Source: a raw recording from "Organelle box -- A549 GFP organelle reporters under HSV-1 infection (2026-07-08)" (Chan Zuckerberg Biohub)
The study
Live A549 human lung adenocarcinoma cells, each well carrying one GFP-tagged organelle marker (SEC61B, TOMM20, TOMM70, PEX3 or ATP1B3), are left uninfected or given mCherry-tagged herpes simplex virus 1 (HSV-1) at MOI 3 and imaged every 3 h on a spinning-disk confocal.

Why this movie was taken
It is one of 32 infected fields (wells B4, C4) filmed with the peroxisome marker PEX3, alongside 18 uninfected fields (A4, D4); it was not chosen for what it shows. Four panels of one field: top left, GFP-PEX3 (maximum projection, which may not span the whole cell depth); top right, label-free phase, one plane; bottom left, the virus's mCherry, which fills infected cells, one plane; bottom right, Hoechst (DNA), one plane. Seven frames, at 0, 3, 6, 9, 12, 15 and 18 h after virus was added; 0.351 µm per pixel. Contrast is fixed, with gamma 0.7 on fluorescence; the brightest parts can saturate. Bleaching, drift and focus are uncorrected. Cells can move, divide or detach unseen between frames.

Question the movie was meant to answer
Do the peroxisome signal, cell shape, viral mCherry and nuclear DNA stain change over 18 h after virus addition, and if so when and in which cells?

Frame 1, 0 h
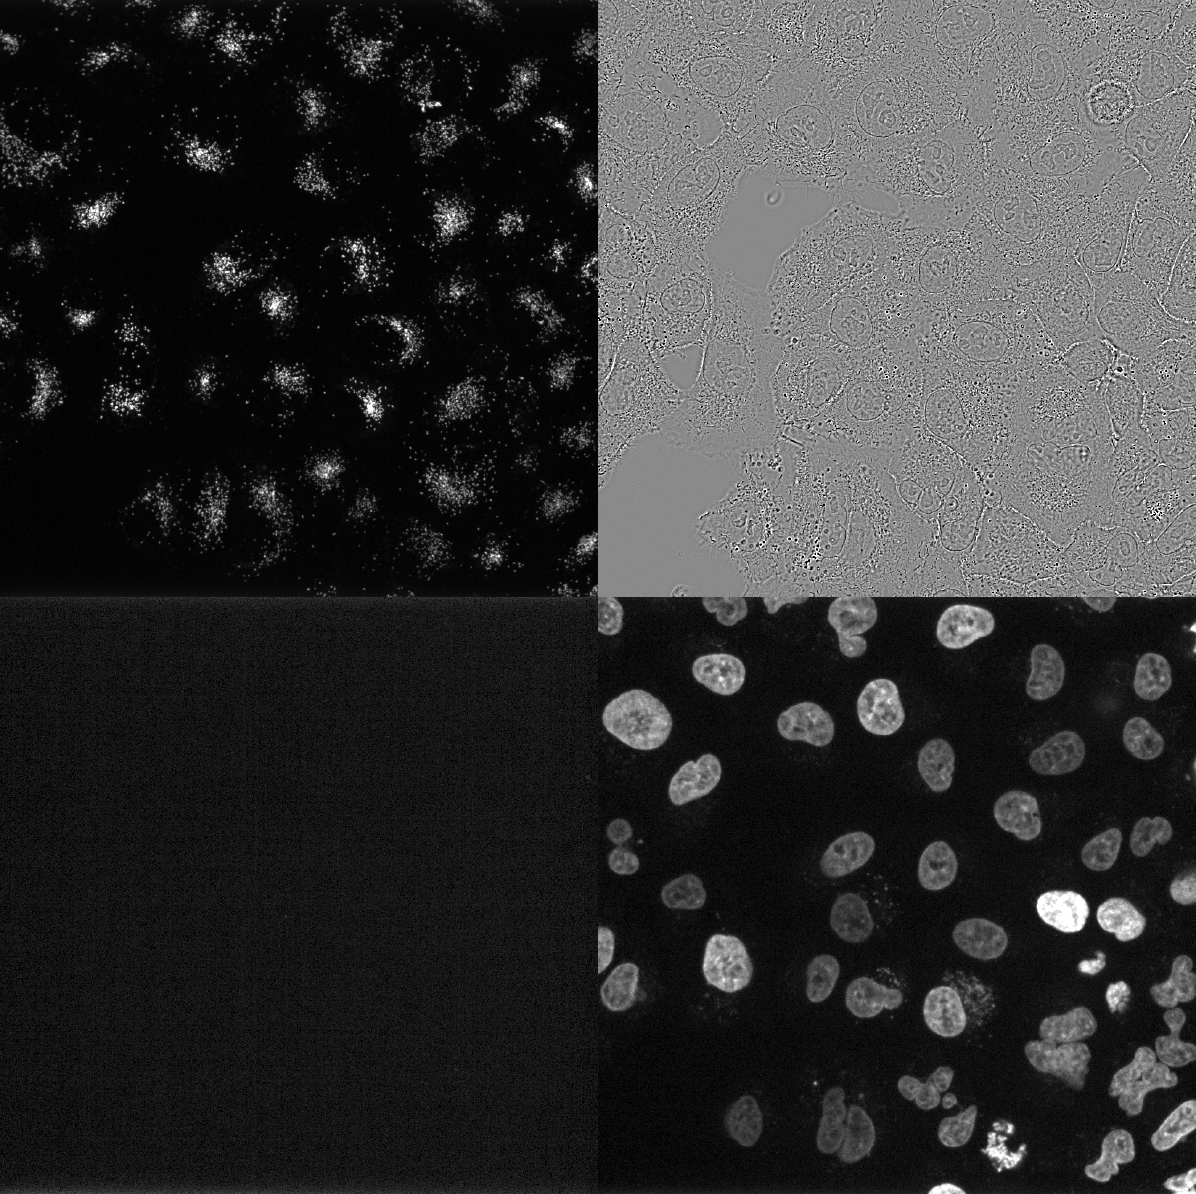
These A549 lung epithelial cells are at the start of an infection, with virus just added and no viral gene expression yet detectable: the mCherry panel holds only uniform background. PEX3 is a membrane protein that helps build peroxisomes, the small organelles that oxidise fatty acids, make ether lipids and host antiviral MAVS signalling. Its GFP tag marks them as separate puncta, densest beside each nucleus, often in a crescent or cap, and thinning toward the periphery. That is probably the usual microtubule-organised distribution.

HSV-1 delivers its genome into the nucleus, and from other work its replication compartments push host chromatin aside, while peroxisome numbers can rise in infected cells. The experiment asks whether such changes appear here, and in which cells relative to mCherry.

For now the cells are flat and well spread in a sheet with a few gaps, nuclei and nucleoli clear in phase, with one rounded cell. Hoechst shows textured chromatin filling most nuclei, but their brightness, size and shape differ widely. Several are lobed or fragmented, and a few compact, very bright or clumped ones may be mitotic or dying. This variety precedes any viral effect, so later nuclear changes must be judged against it.

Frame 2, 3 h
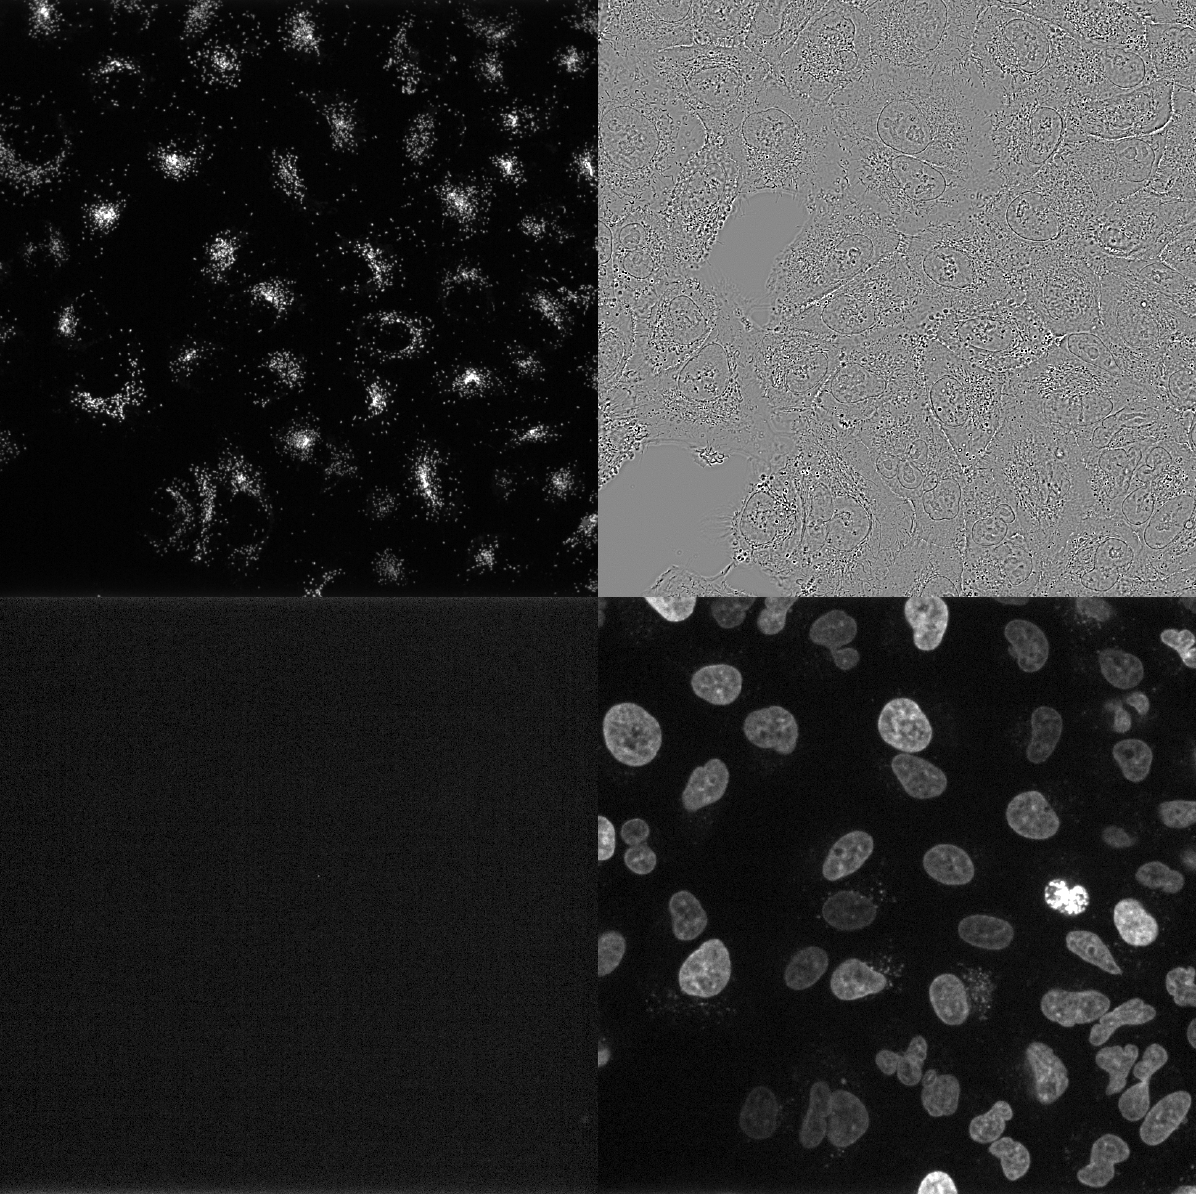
The cells are still behaving like a growing, migrating epithelium, with no sign yet of viral takeover. The mCherry panel remains at background, which fits genome delivery and early transcription too weak for this reporter, but it cannot show which cells the virus has entered.

The cell cycle continues. The brightest nucleus of the first frame probably became the strongly condensed, notched one now in nearly the same place, which looks like prophase. Where the ragged clump of chromatin lay, two smooth nuclei now sit side by side, and the two compact bright masses have given way to elongated interphase nuclei. Those clumps were therefore probably dividing rather than dying, though the divisions themselves fell between frames.

Spreading cells have narrowed the upper gap. Peroxisomes remain discrete PEX3 puncta without a clear general increase; one cell now has them ringing its nucleus, probably ordinary redistribution along microtubules. Lobed nuclei persist and most others keep textured chromatin, with no consistent marginalisation.

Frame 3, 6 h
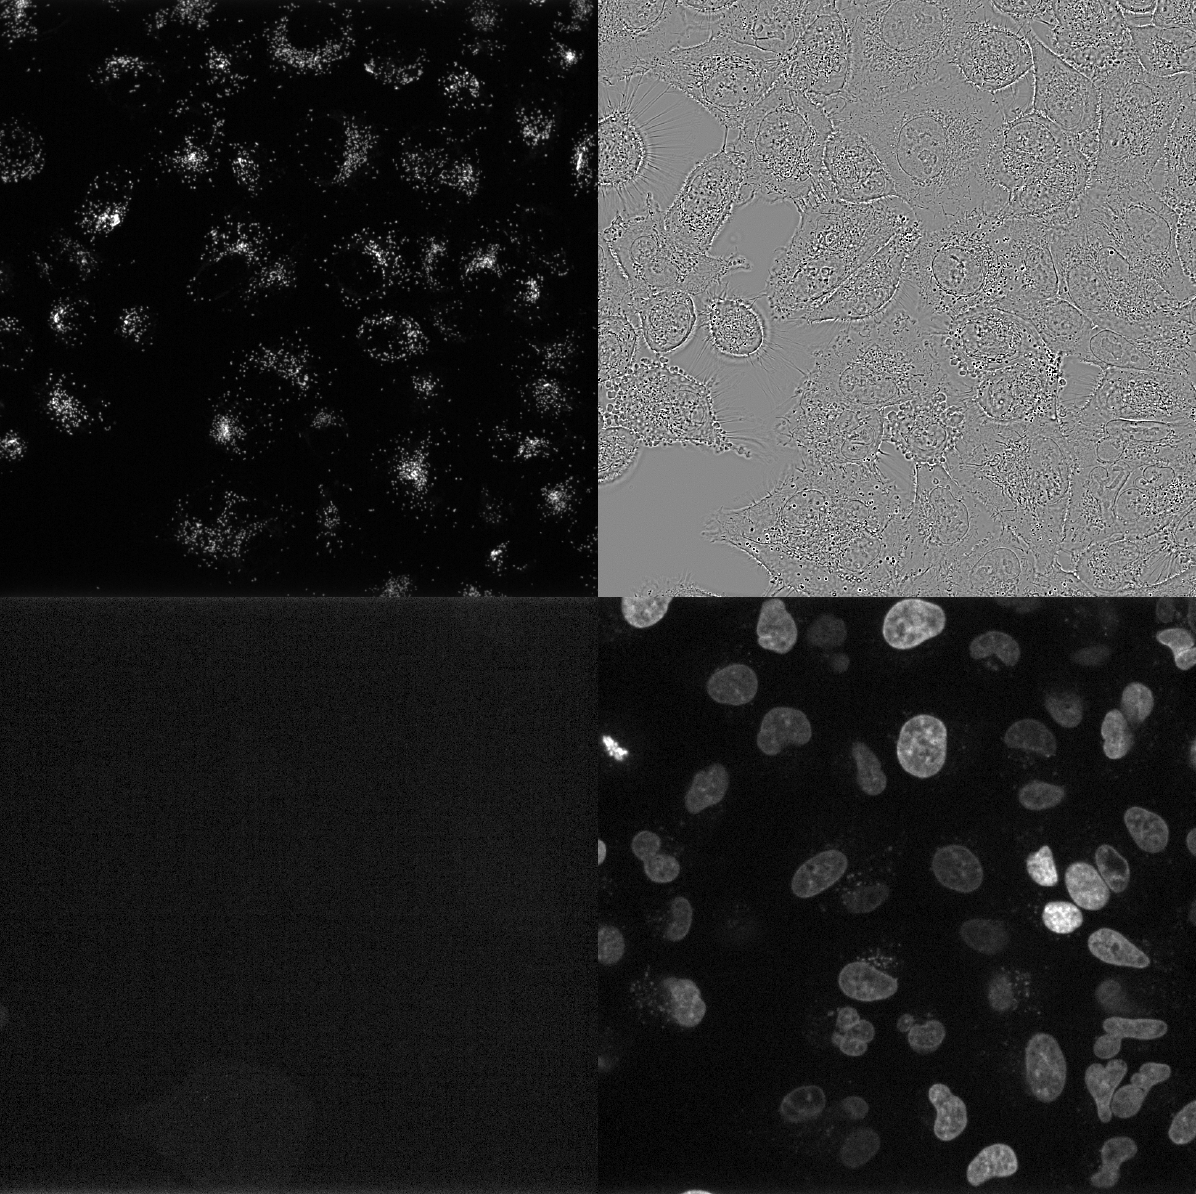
The first sign of viral gene expression now appears. One broad, spread cell near the lower gap shows very faint mCherry, with a trace in a cell at the left edge. Two still weaker patches, just above background, fill a cell at the upper edge and one beside the newly divided daughters. The rest stay at background, which does not rule out infection below detection.

Nuclei may already be changing in step. One in the broad cell and one within the patch beside the daughters have Hoechst-poor interiors and bright rims, possibly early replication compartments.

Cell shape is changing more widely than mCherry. Some cells have pulled in, leaving retraction fibres and blebbed or beaded margins, opening new gaps on the left and widening the lower one. HSV-1 can loosen adhesion before the reporter is visible. One rounded cell is simply mitotic: the large, bright nucleus of 3 h has probably become its metaphase-like plate. The prophase-like nucleus has apparently divided, leaving two compact, bright daughters.

In several cells PEX3-marked peroxisomes are looser around the nucleus. Their total signal is about a quarter lower than at 3 h, with little change in number. Dimmer, blurred nuclei may just lie outside the Hoechst plane as cells round.

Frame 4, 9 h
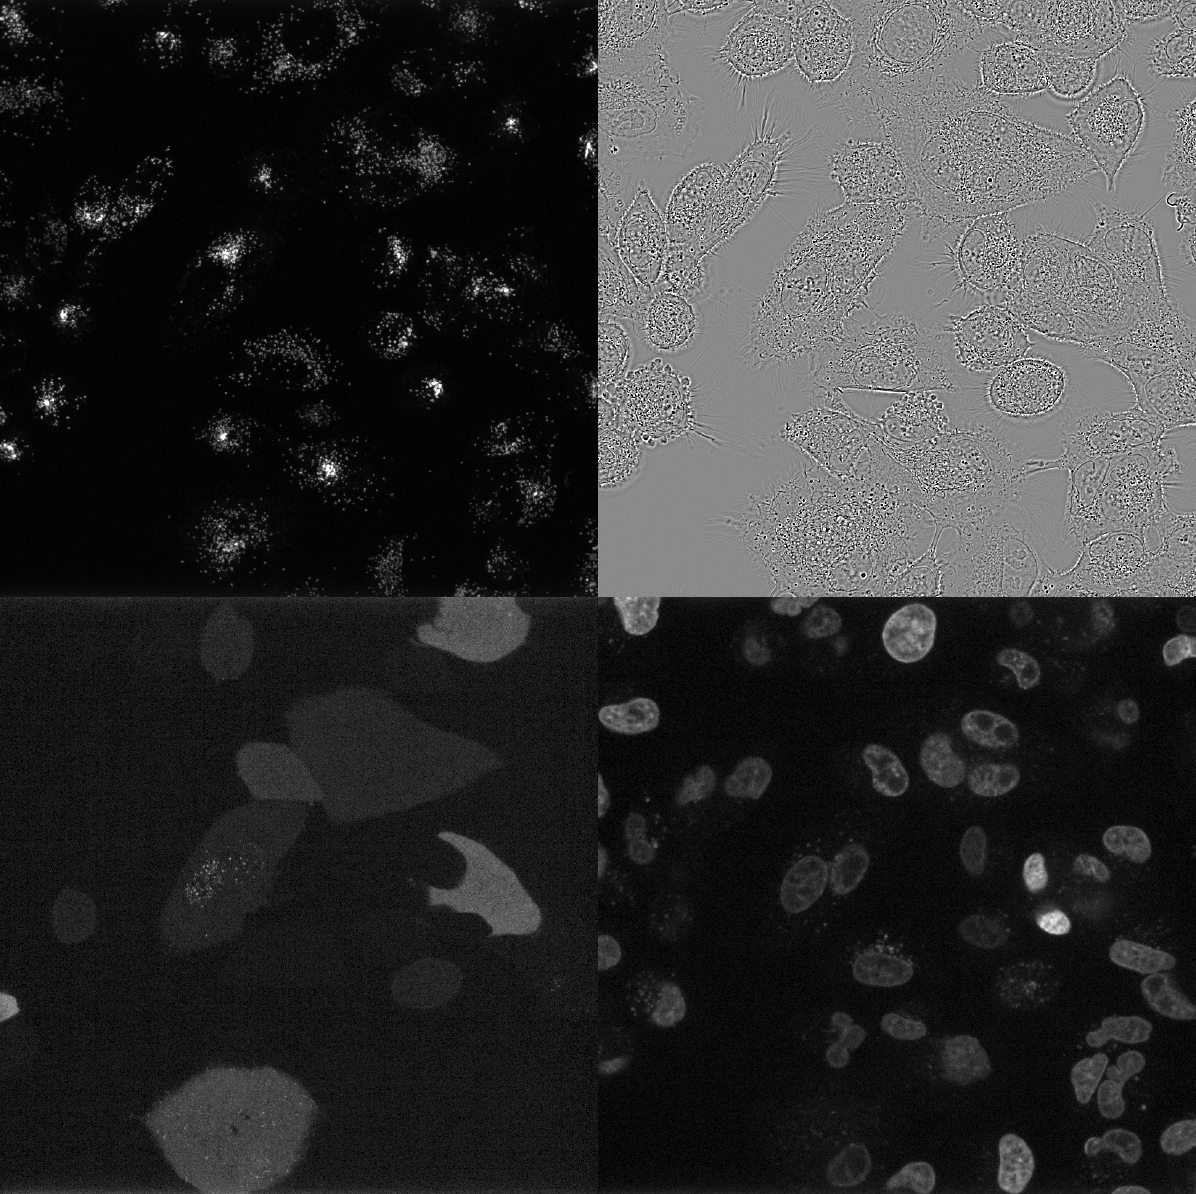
Viral gene expression has switched on across much of the field: about ten cells or tight groups now clearly carry mCherry, and about six more sit just above background. The broad cell that was faint at 6 h is among the brightest, so infection is asynchronous, probably reflecting uneven viral dose and entry.

Nuclei are being remodelled too. Several in mCherry-positive cells, including the large kite-shaped one and its neighbour, show smooth Hoechst-poor voids with chromatin at the rim; a similar nucleus lies in a cell whose mCherry is barely detectable. These are probably viral replication compartments, although enlarged nucleoli could contribute. The kite-shaped area holds three nuclei and two PEX3 clusters in one evenly filled outline, where a flat one-nucleus cell and a separately bordered cell or pair lay at 6 h. That favours fusion, though overlap is not excluded.

Retraction has opened wide gaps, with cells rounding on retraction fibres, as when the cytoskeleton and adhesions fail. PEX3 puncta form a tight cluster in one rounded, weakly mCherry-positive cell but stay scattered in the bright broad one, so peroxisomes follow shape more clearly than reporter level. About a fifth fewer puncta are detectable across the field than at 6 h, perhaps partly because rounding cells leave the imaged depth.

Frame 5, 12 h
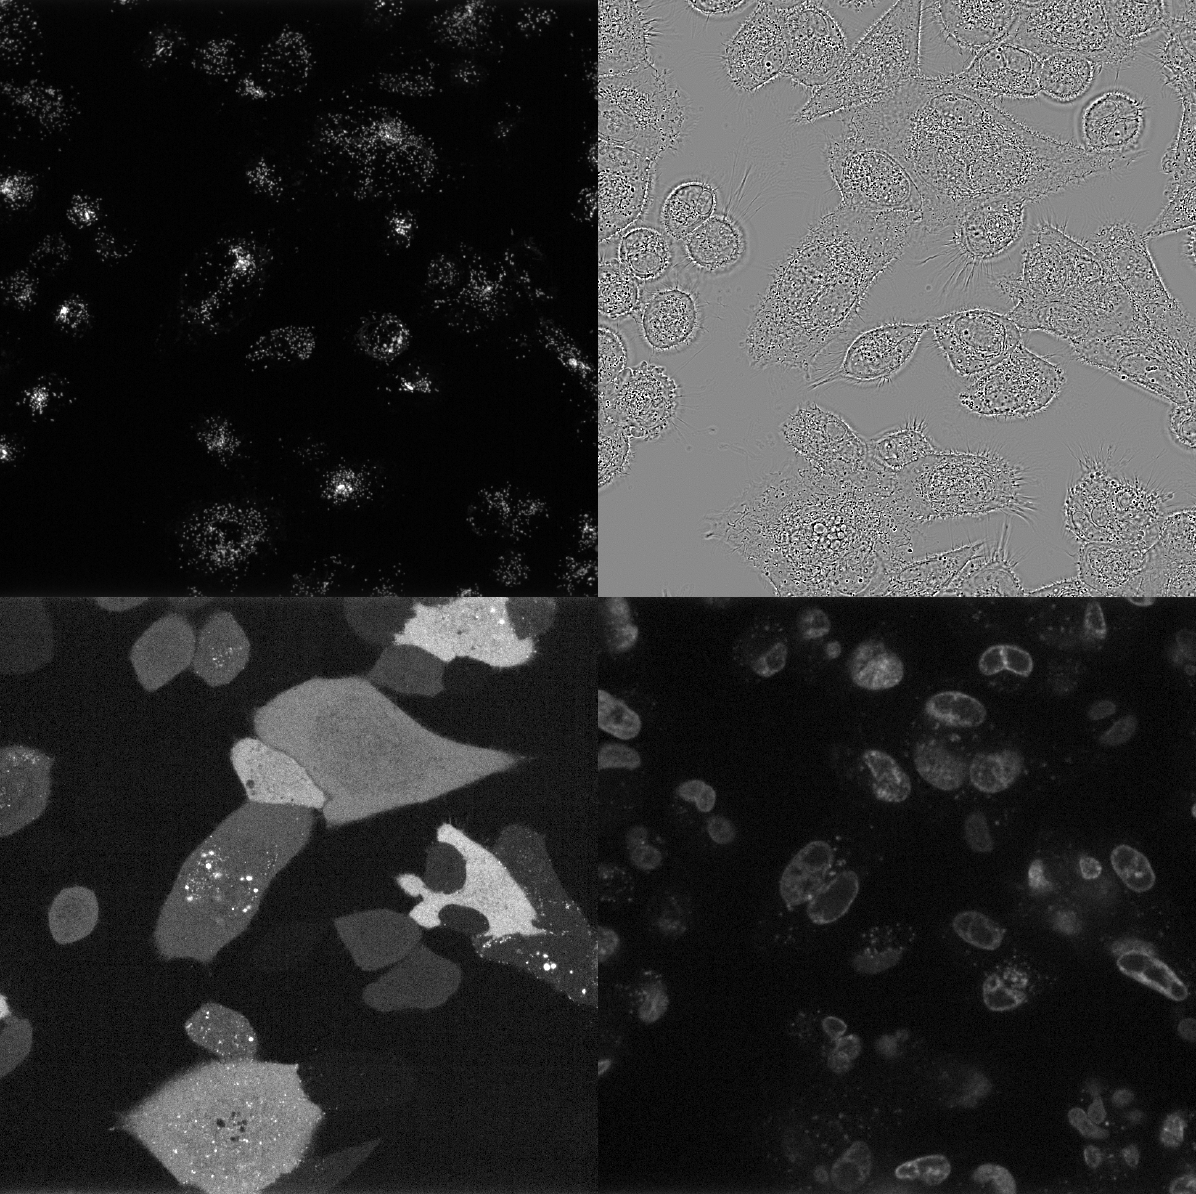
Viral expression is now strong and widespread: more than twenty-five cells carry mCherry, counting the faintest, over about two fifths of the field, and most of those positive at 9 h are much brighter. Neighbours still differ sharply. The brightest branched cell wraps around two dim cells with crisp borders, so their cytoplasm has not mixed. Those two are probably the daughters of the division seen by 6 h. The kite-shaped area is evenly filled around its three nuclei and its two PEX3 clusters have merged into one field of puncta, which supports one multinucleate cell over overlapping cells.

In the elongated binucleate cell, fine mCherry specks have given way to fewer, larger, brighter bodies, and others appear elsewhere. They may be lysosomes or autophagosomes retaining degradation-resistant mCherry, or aggregates. The broad cell has gained mCherry-free vacuoles, which its peroxisomes now ring.

Nuclear remodelling has advanced: more nuclei show a chromatin rim around voids, one split by a chromatin bar, as expected of growing replication compartments. Dimmer Hoechst could partly be focus or bleaching. Some rounded cells still lack mCherry. PEX3 puncta are often looser, and the number detectable across the field has fallen further rather than risen.

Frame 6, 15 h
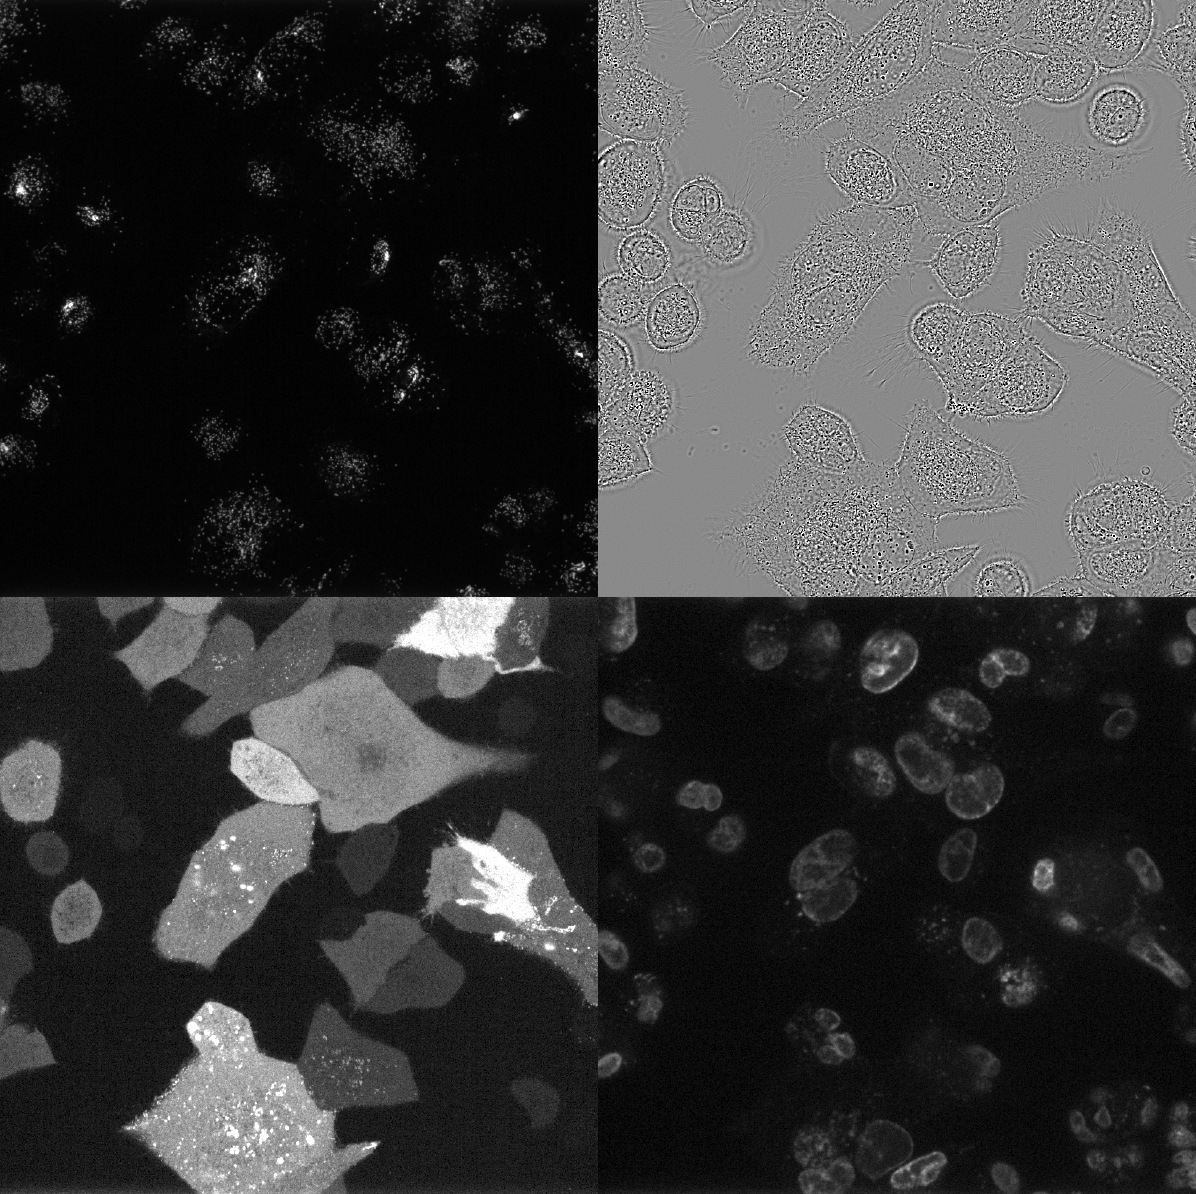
Viral expression is still spreading and intensifying: more than thirty cells now carry mCherry. The elongated binucleate cell has more than doubled in signal, whereas the kite-shaped area has risen only about a quarter, so it may be nearing a plateau. Several rounded cells that lacked mCherry are now faintly positive, so at least some were probably infected below detection when they rounded.

The broad cell now matches its upper neighbour in mCherry, with little border between them. This suggests fusion and mixing, but phase still outlines the neighbour, so overlap or coincidentally equal expression remains possible. A lower neighbour has also brightened but stays dimmer, behind a visible border. The broad cell's vacuoles are no longer evident, its PEX3 ring has scattered, and bright mCherry bodies fill it.

The branched cell has contracted into a saturated, fingered shape, and its small nucleus is no longer visible in the Hoechst plane, so it may be dying. The compact, bright nucleus beside it lies in a dimmer adjacent cell, probably one of the earlier division's daughters.

Two nuclei in the kite-shaped area now show rims around Hoechst-poor interiors, consistent with expanding replication compartments. PEX3 clusters loosen there and in a lower cell whose mCherry has become clear, but tighten in some narrow or rounded cells. Detectable puncta across the field have stopped falling, with no rise.

